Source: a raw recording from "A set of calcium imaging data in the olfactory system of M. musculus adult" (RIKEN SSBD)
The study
The authors use in vivo two-photon calcium imaging in adult mice to compare activity during nasal airflow (natural breathing, artificial sniffing or continuous flow) and during odors, in sensory neurons, their axon terminals in glomeruli, and mitral/tufted cells.

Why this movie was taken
It is one of a series of short scans of the dorsal olfactory bulb, recording ongoing activity in mitral/tufted cell dendrites in glomeruli (GCaMP3, brighter when calcium rises) of an anesthetized mouse. No odor is listed; sniff times and the airflow condition are unknown. Both panels show the same 509 x 56 µm strip, 0.66 µm per displayed pixel. Top: fluorescence, gray, lightly smoothed. Bottom: dF/F, blurred by 5 µm: black no change, red +12%, yellow +32%, white +60% or more, blue -10%, cyan -20%. The baseline is the mean of the whole movie, so blue means below that spot's own average, not necessarily inhibition. 120 frames, 0.061 s apart, 0.0 to 7.3 s. No motion or bleaching correction, so drift, bleaching and noise can also produce color. Individual glomeruli are not labelled.

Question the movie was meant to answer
Without a listed odor, does dendritic calcium change over these seconds and, if so, where, when and with any regular rhythm?

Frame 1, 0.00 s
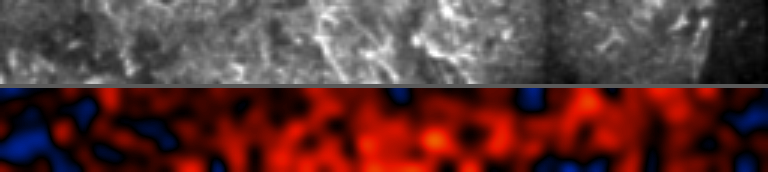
Mitral and tufted cells, the output neurons of the olfactory bulb, send apical dendrites into glomeruli, where sensory axons sharing one odorant receptor release glutamate onto them. Periglomerular and short-axon cells shape that input. Calcium enters the dendritic tufts through glutamate receptors and voltage-gated channels and brightens GCaMP3. In other work, nasal airflow alone can drive this pathway, because olfactory sensory neurons respond to mechanical pressure as well as odors, so tufts can follow breathing without any listed odor. The movie asks whether they do so here, and in which glomeruli.

The strip is long enough to cross several glomeruli. Thin bright processes, some running obliquely, are probably labeled dendrites within diffuse neuropil, and the dark gap toward one end probably separates neighboring glomeruli or marks a vessel.

Dendritic calcium already appears modestly raised through the middle of the strip and in the tissue beyond the gap, about 5–8% above its own mean on average with small spots near 20%, while the opposite end sits near its mean. The scan may have caught a shared depolarization under way, perhaps from an inhalation. Bleaching would also make an early frame look high, though the uneven pattern argues against uniform bleaching alone. One frame cannot show rhythm.

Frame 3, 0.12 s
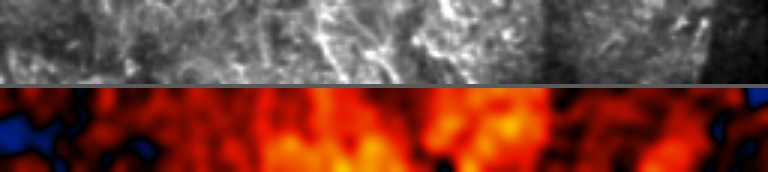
Mitral and tufted dendrites in the middle of the strip are taking in more calcium. Over two successive frames their dF/F climbs from about 6–8% to about 16% above the mean on average, with spots near 30%. Bleaching could only dim the signal, and the bright processes hold their positions, so neither bleaching nor sideways drift explains this rise.

The rise fills two neighboring territories, separated by a weaker band that matches dim tissue between the dendrites. One stops abruptly at the dark gap, as expected if each is a glomerulus whose tufts share one receptor's input. The territory beside the gap makes most of its climb in the first step and its neighbor in the second, so they start within about one 61 ms frame of each other. That suggests a common drive, possibly an inhalation, though coupled network activity could do the same.

Beyond the gap, tissue stays near 5–6% above its mean while one patch strengthens, and the opposite end barely changes. The shared depolarization suggested earlier therefore looks more glomerulus-selective. GCaMP3 reports with a lag, so the underlying spiking probably began earlier.

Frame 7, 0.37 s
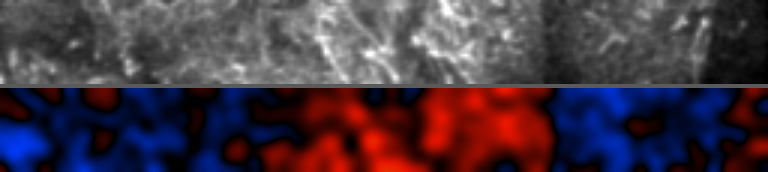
The dendritic calcium transient has peaked and is now decaying, probably because mitral and tufted firing has slackened and pumps and exchangers are clearing calcium from the tufts. The two middle territories crest at about 0.18 s, with one spot beside the dark gap near 30% above its mean, then fall to roughly 5–15%. This fall partly reflects how quickly GCaMP3 releases calcium, so the drive may have stopped sooner.

At the crest, weaker calcium also rises in tissue on both sides, so the event is broader and more graded than the glomerulus-selective one I suggested. Tissue beyond the gap drops below its mean by 0.31 s and much of the opposite end by 0.37 s, while the middle stays above. That sharp step at the gap supports separate glomeruli with different input strength or inhibition.

Bleaching is unlikely to produce a rise and such a fast, uneven fall; slight focus movement with breathing could contribute. One transient fits an inhalation, but rhythm needs a second.

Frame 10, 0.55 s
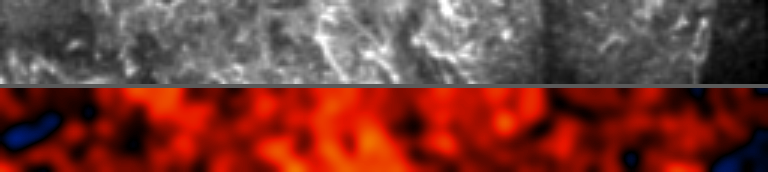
A second calcium rise is under way in the mitral and tufted dendrites, so their drive has probably returned, and it reaches glomeruli in sequence. The middle territory farther from the dark gap refills first, climbing by 0.43 s to about 14% above its mean on average at 0.49 s, with spots near 24%. Its neighbor beside the gap keeps declining until about 0.43 s and reaches about 9% only at 0.55 s. This reverses the slight order of the first rise. Tissue toward the opposite end follows progressively, and tissue just beyond the gap, lowest near 0.4 s, is raised by about 6% at 0.55 s.

Staggered timing could reflect different sensory latencies, input strengths or local inhibition. The dendrites hold their positions, though a slight focus shift could add to the nearly strip-wide rise.

The middle crests lie about 0.3–0.4 s apart, near 3 Hz, within the 2–4 Hz breathing range reported for anesthetized rodents [PMC7378796]; two crests suggest a rhythm but cannot establish it.

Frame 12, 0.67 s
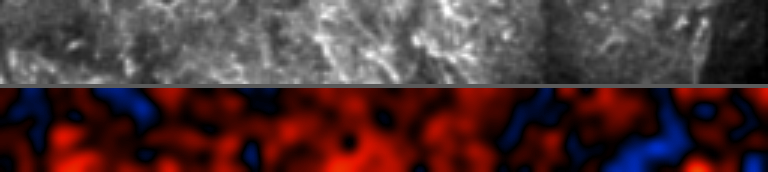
Mitral and tufted dendrites in the middle of the strip keep slightly raised calcium as the second rise subsides, probably because drive has paused. Most of the fall comes in one 61 ms step: by 0.61 s the territory farther from the gap has dropped from about 14% to 7% above its mean, and the strip as a whole has lost about 4% dF/F. By 0.67 s the decline has largely stopped.

In other work, GCaMP3 transients fell over about 0.2 s in heart cells [PMC4630588]. The drop here would be too quick if the movie mean were the resting level, but the mean includes activity. If rest lies well below it, a smaller fraction of the signal was lost and calcium clearance could account for the fall. A brief focus or brightness shift could still add to it, although the processes stay in place.

The territory farther from the gap holds about 6% above its mean and its neighbor about 3%, fitting residual calcium or continuing weak drive. The next rise will test the 3 Hz estimate.

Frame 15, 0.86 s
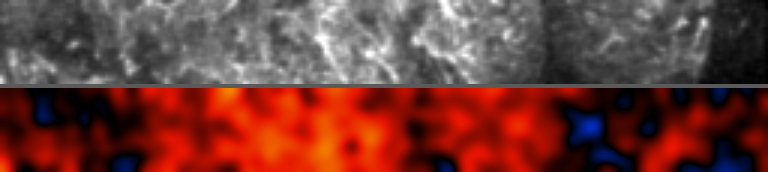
Mitral and tufted dendrites are taking up calcium for a third time, so excitatory drive has probably returned on a repeating cycle. The middle territory farther from the dark gap leads again: its dF/F climbs from 0.74 s to about 13–14% above its mean by 0.80–0.86 s, with spots near 23%. Its neighbor beside the gap weakens slightly at 0.74 s, begins to recover at 0.80 s and fills to about 8% by 0.86 s. This lag repeats the order of the second rise and could reflect slower or weaker sensory input or stronger local inhibition.

Tissue beyond the gap stays at or just below its mean through 0.80 s while the middle climbs, so a uniform brightness change cannot explain the early rise. It begins to recover only at 0.86 s.

Crests near 0.18, 0.55 and 0.86 s average about 0.34 s apart, strengthening the 3 Hz estimate. Breathing-driven airflow is a likely source, but breathing-linked focus movement would share that period.

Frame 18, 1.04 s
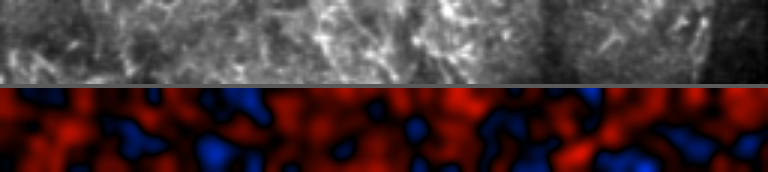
Mitral and tufted dendrites are clearing the third calcium load, probably because excitatory drive has lapsed and pumps and exchangers now outpace entry. The leading middle territory declines stepwise from its 0.86 s crest, from about 13% above its mean to 11%, 7% and then 3% at 1.04 s. Its neighbor beside the dark gap holds about 8–9% until 0.92 s before falling, consistent with its later rise.

Tissue beyond the gap stays patchy, slightly above its mean, and does not fall with the middle until the last frame, so a uniform brightness shift cannot explain the decline. The pace over three frames is reasonable for GCaMP3, especially as the mean is not a resting level and calcium may be only partly cleared.

The leading territory now sits lower than in its troughs near 0.37 and 0.67 s, so the load left behind by each cycle is shrinking. No fourth rise has begun by 1.04 s, but with crests about 0.34 s apart it would only just be due.

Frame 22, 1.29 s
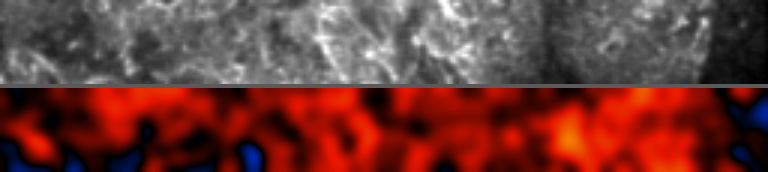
Mitral and tufted dendrites probably receive a fourth bout of excitation, and this time the glomerular tissue just beyond the dark gap responds most strongly. The middle territory farther from the gap leads faintly at 1.17 s, and at 1.23 s nearly the whole strip rises. The middle then levels off near 6–9% above its mean, but tissue beyond the gap climbs again to about 11%, with spots near 22%, which could reflect slower or stronger input there, or weaker inhibition.

The dim far end stays near its mean, so a uniform brightness change cannot explain this. An oblique process beyond the gap looks more ring-like from 1.23 s, so a small local shift may contribute there.

The fourth rise keeps the beat: shared crests near 0.18, 0.55, 0.86 and 1.29 s average about 0.37 s apart, close to 2.7 Hz, and the unequal steps are within one or two 61 ms frames. Breathing could produce this through either airflow or tissue movement.

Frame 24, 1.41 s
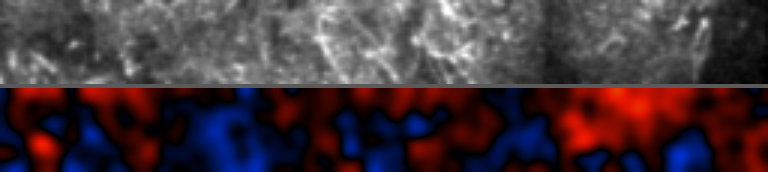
Mitral and tufted dendrites beyond the dark gap hold their calcium longer than their neighbors, probably because their glomerulus receives more prolonged excitation or weaker inhibition. Their dF/F averages about 9% above the mean at 1.35 s and 4% at 1.41 s, when one side of this tissue still holds about 7% and the other is near its mean. Both middle territories drop from about 6–8% to near their means in two frames, and tissue toward the opposite end also returns to about its mean. The sharp difference across the gap again supports separate glomeruli.

The fall takes about two frames, as after the earlier crests, and does not require the focus to change: GCaMP3 could lose this much if rest lies below the mean. The ring-like process beyond the gap does look like a simple oblique streak again by 1.41 s, so slight local movement may add to it. The fourth rise therefore still counts as a shared cycle in step with the first three, although movement that shares the breathing period cannot be ruled out.

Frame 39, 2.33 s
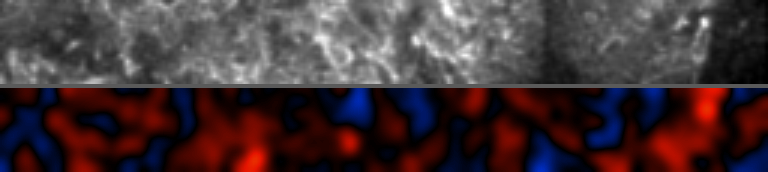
Mitral and tufted dendrites keep pulsing together, though more weakly, while those at the end opposite the gap have their own bout of excitation. Most territories crest again near 1.65 s and 2.02 s, with dips between, about 0.36 s apart and on the beat of the first four rises. The middle reaches only about 2–3% above its mean at 1.65 s and 4–5% near 2.0 s, so the drive is weaker or the tufts respond less.

A compact group of bright processes at the opposite end is raised by 1.65 s, averages about 10–12% near 1.84 s with spots near 24%, and has mostly faded by 2.08 s. It stays high through the dip that the rest of the strip shows at 1.77–1.84 s. This suggests extra input to one glomerulus or a few tufts.

Tissue beyond the gap falls to about −3% by 1.53 s and near −6% from 1.77 to 1.90 s, then recovers to about 2% at 2.02 s, so its own slow decline is added to the beat. Most of the strip dips again near 2.20 s and starts upward by 2.33 s. A 2–3 Hz rhythm therefore continues at reduced size.

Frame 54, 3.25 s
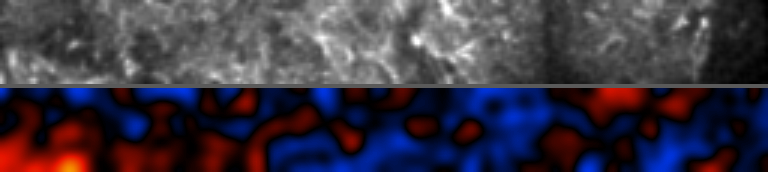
Mitral and tufted dendrites in the two middle territories probably pass through a lull in average drive, while the weak shared beat continues and neighboring glomeruli add their own time courses. Most of the strip crests near 2.39, 2.69 and 3.12 s, again 0.3–0.4 s apart. Between 2.57 and 2.94 s the middle sits about 1–6% below its mean, lowest at 2.88 s, yet tissue just beyond the dark gap rises to about 7% at 2.69 s and stays raised until about 2.82 s, again with a sharp step between them.

On the other side of the middle, a separate territory builds from its edge at 2.94 s to about 7% at 3.07 s, with spots near 20%, then subsides by 3.25 s. It ends at the same border as before, as a glomerulus would, and its processes brighten in place. The end opposite the gap then brightens locally to about 9%, with spots near 24%, too newly to interpret.

The middle does refill on the beat, to about 3% at 3.07 s in the territory farther from the gap, but weakly. Dendritic calcium is now a small common rhythm with larger local changes on top.

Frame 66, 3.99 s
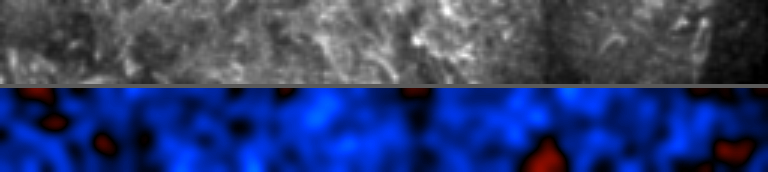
Mitral and tufted dendrites at the end opposite the gap probably complete another local bout of excitation, then clear their calcium. The rise that was too new to interpret at 3.25 s holds near 7–9% above its mean through 3.49 s, falls to about 3% by 3.55 s and is gone by 3.67 s. This end was also active near 1.84 s, so its glomerulus may receive its own intermittent input.

The shared beat is now very weak: most territories rise a few percent near 3.43–3.49 s and barely again near 3.74 s. The timing still fits a cycle of about 0.36 s, but a single rise this small would not be convincing alone.

The strip then sinks. The middle territory farther from the gap is already about 5% below its mean at 3.86 s, and by 3.93–3.99 s almost every territory on both sides of the gap is about 4–8% below. A decline spread over two or three frames fits fading calcium as drive pauses, although a shared focus or brightness change could contribute.

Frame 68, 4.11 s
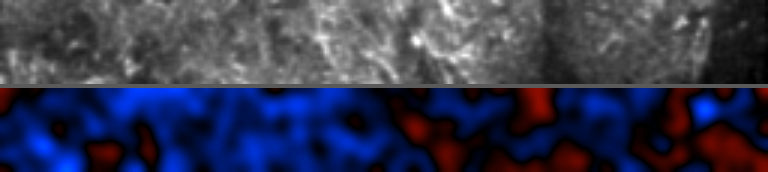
Mitral and tufted dendrites are probably recovering from the low point at 3.99 s, as a weak pulse of drive returns on the shared beat. The middle territory farther from the dark gap lifts from about 8% to 4% below its mean by 4.11 s, and the territory beside the gap and the tissue beyond it climb from about 6% below to within 1% of theirs. Tissue toward the opposite end follows only slightly.

The faint shared rise near 3.74 s came about 0.37 s earlier, so another is due now at the 2.8 Hz pace. Because the low lasts several frames and lifts unevenly, a one-frame brightness dip is unlikely. A shared focus change could still do some of this.

The few raised patches lie largely in dim tissue at the gap, between the middle territories and near the far end, where noise weighs most in dF/F. I would not read them as glomerular activation.

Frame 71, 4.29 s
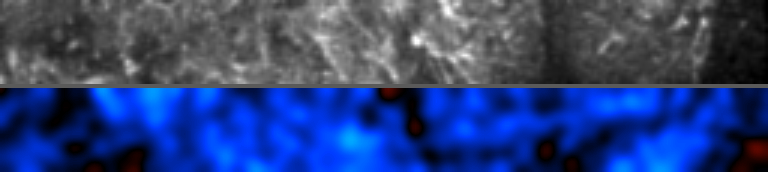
Mitral and tufted dendrites on both sides of the dark gap sink again, probably because the weak pulse at 4.11 s has passed and calcium clearance outpaces entry. The middle territory farther from the gap moves from about 4% to 9% below its mean. The territory beside the gap and the tissue beyond it change little at 4.17 s, then fall to about 7–8% below by 4.29 s, the lowest the strip as a whole has been.

A decline spread over two or three frames fits the falling phase of another shared cycle, now riding on a lower average level, better than a one-frame brightness dip. The dim far end does not fall steadily with the rest, though it is noisy. The processes keep their positions, but a slow focus change remains possible; bleaching is too slow for this step, though it may lower the average.

One raised patch I had assigned to dim tissue between the middle territories actually overlies a compact bright structure. It stays near 4–7% through 4.23 s and is gone at 4.29 s, so either a brief local calcium signal or slight displacement could explain it.

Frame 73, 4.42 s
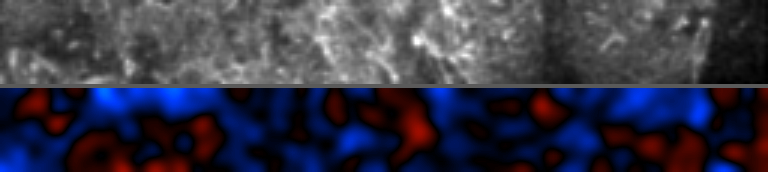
Mitral and tufted dendrites are probably leaving the low point as the next shared pulse of excitation arrives, but no glomerulus has produced a large transient. Most tissue on both sides of the dark gap is about 6–8% below its mean at 4.36 s, then lifts by about 4–6% in one step, to within about 2% of its mean at 4.42 s.

A rise this quick is possible for GCaMP3, so speed alone does not exclude activity. It is nearly strip-wide, as the earlier shared rises were, while the dim far end hardly changes. Parts of the tissue beyond the gap and toward the opposite end remain low beside raised patches, so a small focus shift could contribute.

The compact bright structure between the middle territories regains about 7%, still compatible with local calcium or slight displacement. The low points near 3.99 and 4.29 s are about 0.3 s apart, and this lift follows the 4.11 s rise by about one cycle, so the 2–3 Hz beat is still present around a lower average.

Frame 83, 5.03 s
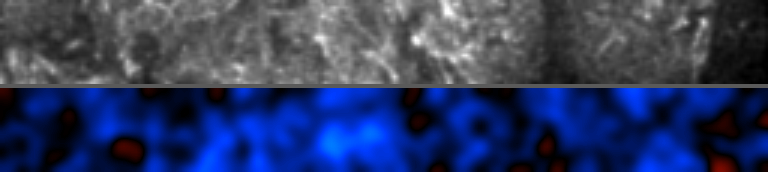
Mitral and tufted dendrites pulse together twice more, and the glomerulus beside the dark gap clearly leads the second pulse. Most of the strip crests near 4.47 s, falls to about 3% below its mean by 4.72 s, and crests again near 4.85–4.91 s. At 4.78 s the territory beside the gap jumps about 7%, from below to above its mean, and stops sharply at the gap while tissue beyond it is still low. One frame later that tissue joins. Receptor-specific input to neighboring glomeruli would produce such a step; a uniform brightness change would not.

The rise looks strongest along one long edge, but the strip is built up line by line, and that edge also stays high longest at 4.97 s. Scan timing therefore probably explains much of the edge pattern, and tilt is not required. By 5.03 s most of the strip is about 3–8% below. This fall within 0.12 s is steep for GCaMP3, so movement may add to it.

The middle territory farther from the gap, which led early, barely reaches its mean and is lowest at 5.03 s. Its average drive has probably waned, although its early peaks raise its baseline and slow bleaching could add.

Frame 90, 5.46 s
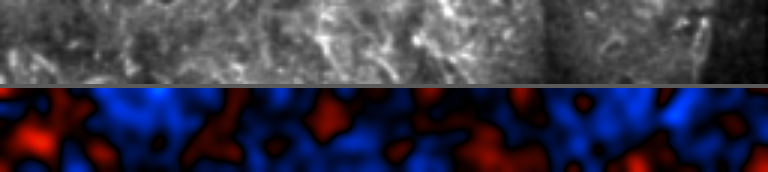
Mitral and tufted dendrites beside the dark gap answer another shared pulse, while a few tufts at the end opposite the gap hold a weak local signal. Nearly the whole strip is about 2–7% below its mean at 5.09 s. The territory beside the gap then rises by about 7% in one frame, to 2–3% above its mean at 5.15–5.21 s, while tissue beyond the gap stays low, and falls back by 5.33 s. Other territories rise less. The crest near 5.20 s comes about 0.3 s after the last, so this probably is the beat and not flicker.

At the opposite end a compact spot stays about 4–8% above its mean from 5.15 to 5.46 s, peaking near 14%. It lies where activity appeared near 1.84 and 3.3 s, but it is smaller, so perhaps only one or a few tufts receive input; slow displacement could mimic it.

The middle territory farther from the gap remains about 3–9% below its mean until 5.40 s, then nearly reaches it, with a raised spot that needs to last before it counts as activity. The opposite-end bouts, about 1.5–2 s apart, are too few to show a slower rhythm.

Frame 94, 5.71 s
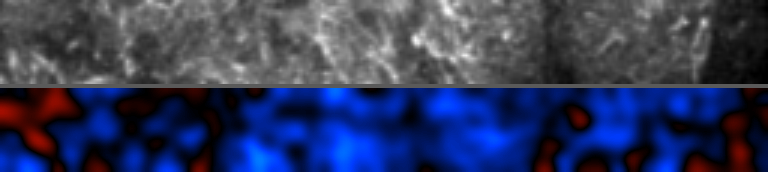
Mitral and tufted dendrites across most of the strip complete another weak shared cycle, then sink. Most of the strip averages close to its mean at 5.52–5.58 s, about 0.36 s after the previous crest, and falls to 3–4% below by 5.71 s. Both middle territories end about 6–7% below their means. The raised spot in the territory farther from the gap is gone by 5.52 s, so it fails the persistence test I set.

At the opposite end, the compact spot fluctuates between about 3 and 8% above its mean and is only 2% up by 5.71 s. The local bout that began near 5.15 s has therefore lasted roughly half a second and is fading, which favors local input over single-frame flicker, though slow displacement remains possible. The adjoining tissue rises to about 3% at 5.58 s and fades within two frames, stopping short of the middle, as its share of the common pulse.

Beyond the gap, the rise hugs one long edge and is mostly lost by 5.71 s. Scan-line timing could contribute to such an edge, so it need not mean tissue movement.

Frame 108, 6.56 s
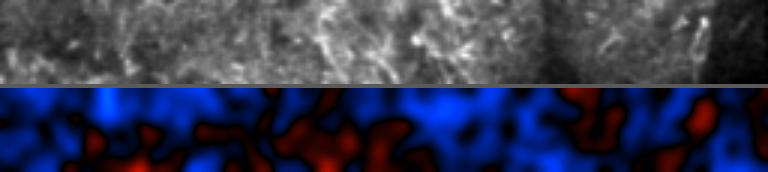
Mitral and tufted dendrites just beyond the dark gap probably receive their own bout of excitation, the clearest one-glomerulus event since the early transients. The core of this tissue is about 3–4% below its mean at 5.83 s, reaches about 13% above it by 6.01 s with spots near 20%, and holds 11–14% through 6.26 s. It then declines to about 7% at 6.44 s and is mostly gone by 6.56 s. Such a sustained, gradually fading signal fits GCaMP3.

Weaker rises elsewhere near 5.94 s largely vanish by 6.13 s, and a smaller lift follows near 6.2 s. These match the shared 0.36 s beat, which probably helped start the local bout. The core persists through the dip between them and stops sharply at the gap, while the middle stays mostly 3–8% below its mean. The oblique process there keeps its shape, so focus change is a weaker explanation; I now give the lingering signal there near 1.4 s more credit.

The opposite end's bout fades by 5.83 s. The middle territory farther from the gap nears its mean at 6.56 s, when the next shared rise would be due, but this is too new to count.

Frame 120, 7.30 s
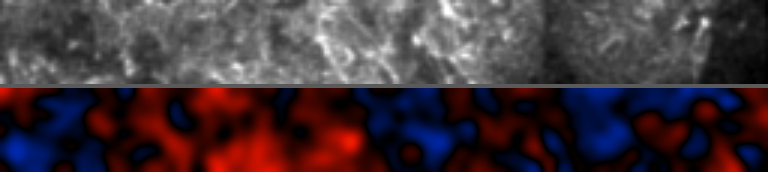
Mitral and tufted dendrites between the middle and the end opposite the dark gap probably receive a late local bout of excitation on top of the shared beat. The faint recovery at 6.56 s crests near 6.61 s and is gone by 6.73 s. Calcium there and in the middle territory farther from the gap then climbs from about 6% below its mean to about 5% above it at 6.98 s, with spots near 18%, eases to near its mean and rises again to 3–4% by 7.30 s. The territory beside the gap stays about 2–6% low through 7.24 s, so uniform brightening cannot explain the bout. Its stronger start along one long edge fits scan-line timing at least partly. The strip-wide crest at 6.98 s, dip at 7.18 s and lift by 7.30 s again match a cycle near 0.36 s.

Over the whole movie, dendritic calcium probably changes without a listed odor. A shared beat of about 2.8 Hz runs from start to finish, largest in the first second and weakest near 3.6 s, with slower local bouts in individual glomeruli. Breathing is its likely source, acting through airflow, though breathing-linked tissue movement cannot be fully excluded.

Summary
Mitral and tufted cells send dendritic tufts into glomeruli, where sensory axons excite them and local interneurons shape the response. Calcium entering the tufts brightens GCaMP3, whose slow kinetics delay and smooth the report of firing. Most of the strip pulses together throughout, with about 20 crests from 0.18 to 6.98 s, on average 0.36 s apart. The early pulses are largest: two middle territories crest near 0.18, 0.5–0.55 and 0.86–0.92 s, from about 8% up to 20% above their means, with spots near 30%. The fourth, at 1.29 s, is strongest beyond the dark gap. Later pulses are only a few percent and weakest near 3.6 s, around an average that falls during the first second and sags again after 3.9 s. Slower local bouts ride on this beat: the end opposite the gap near 1.7–2.0 s, at 3.25–3.5 s and weakly at 5.15–5.6 s; tissue just beyond the gap at 6.01–6.44 s; and tissue between the middle and the opposite end around 6.98 s. Levels below the mean need not signify inhibition, because early peaks and any bleaching raise the average.

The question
Yes: dendritic calcium probably changes without a listed odor, and with a regular rhythm of about 2.8 Hz. The beat is present in both halves of the movie, averages about 2.4–2.9% dF/F amplitude in the middle, beyond the gap and toward the opposite end, but under 1% at the opposite end itself. The strip is high at 0.18, 0.86 and 1.29 s, low at 4.29 and 5.03 s, and the glomerulus beside the gap rises alone up to a sharp edge at 4.78 s. Three other scans of this series show the same 2.7–3.0 Hz beat in some territories while other labeled tissue in the same strip lacks it, so flicker of the light source is unlikely. This pace lies in the 2–4 Hz breathing range reported for anesthetized rodents, in which output neurons lock to breathing without odor [PMC7378796]. The tissue also appears to sway sideways by about 0.05 µm at this pace. That is too little to explain the signal directly, and sharpness shows no matching change, but without sniff times or depth correction movement in depth cannot be excluded.

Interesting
First, the beat does not arrive everywhere at once. The middle territory farther from the gap leads; its neighbor follows by about 20 ms on average, and by nearer 50 ms in the second and third rises, and tissue beyond the gap by about 50 ms. Glomeruli may differ in sensory latency, tufted and mitral share or local inhibition. My confidence is moderate for the order, low for its cause. Faster imaging aligned to sniffs, with and without blocking GABA receptors, would test this.

Second, the end opposite the gap barely follows the beat but was active three times, about 1.5–2 s apart, the last time in only a small spot. Its glomerulus may receive intermittent input or generate slow bursts of its own. My confidence is moderate for local activity but low for periodicity. Longer recordings with nasal airflow blocked or held continuous could separate these sources.

Third, the shared pulses shrank after the first second yet kept their pace. Sensory adaptation, growing inhibition or shallower breathing could explain this, but so could scan-onset bleaching, since the other scans also start high. My confidence is low. Repeated scans with respiration recorded, a calcium-insensitive reference fluorophore and simultaneous axon-terminal imaging would help.

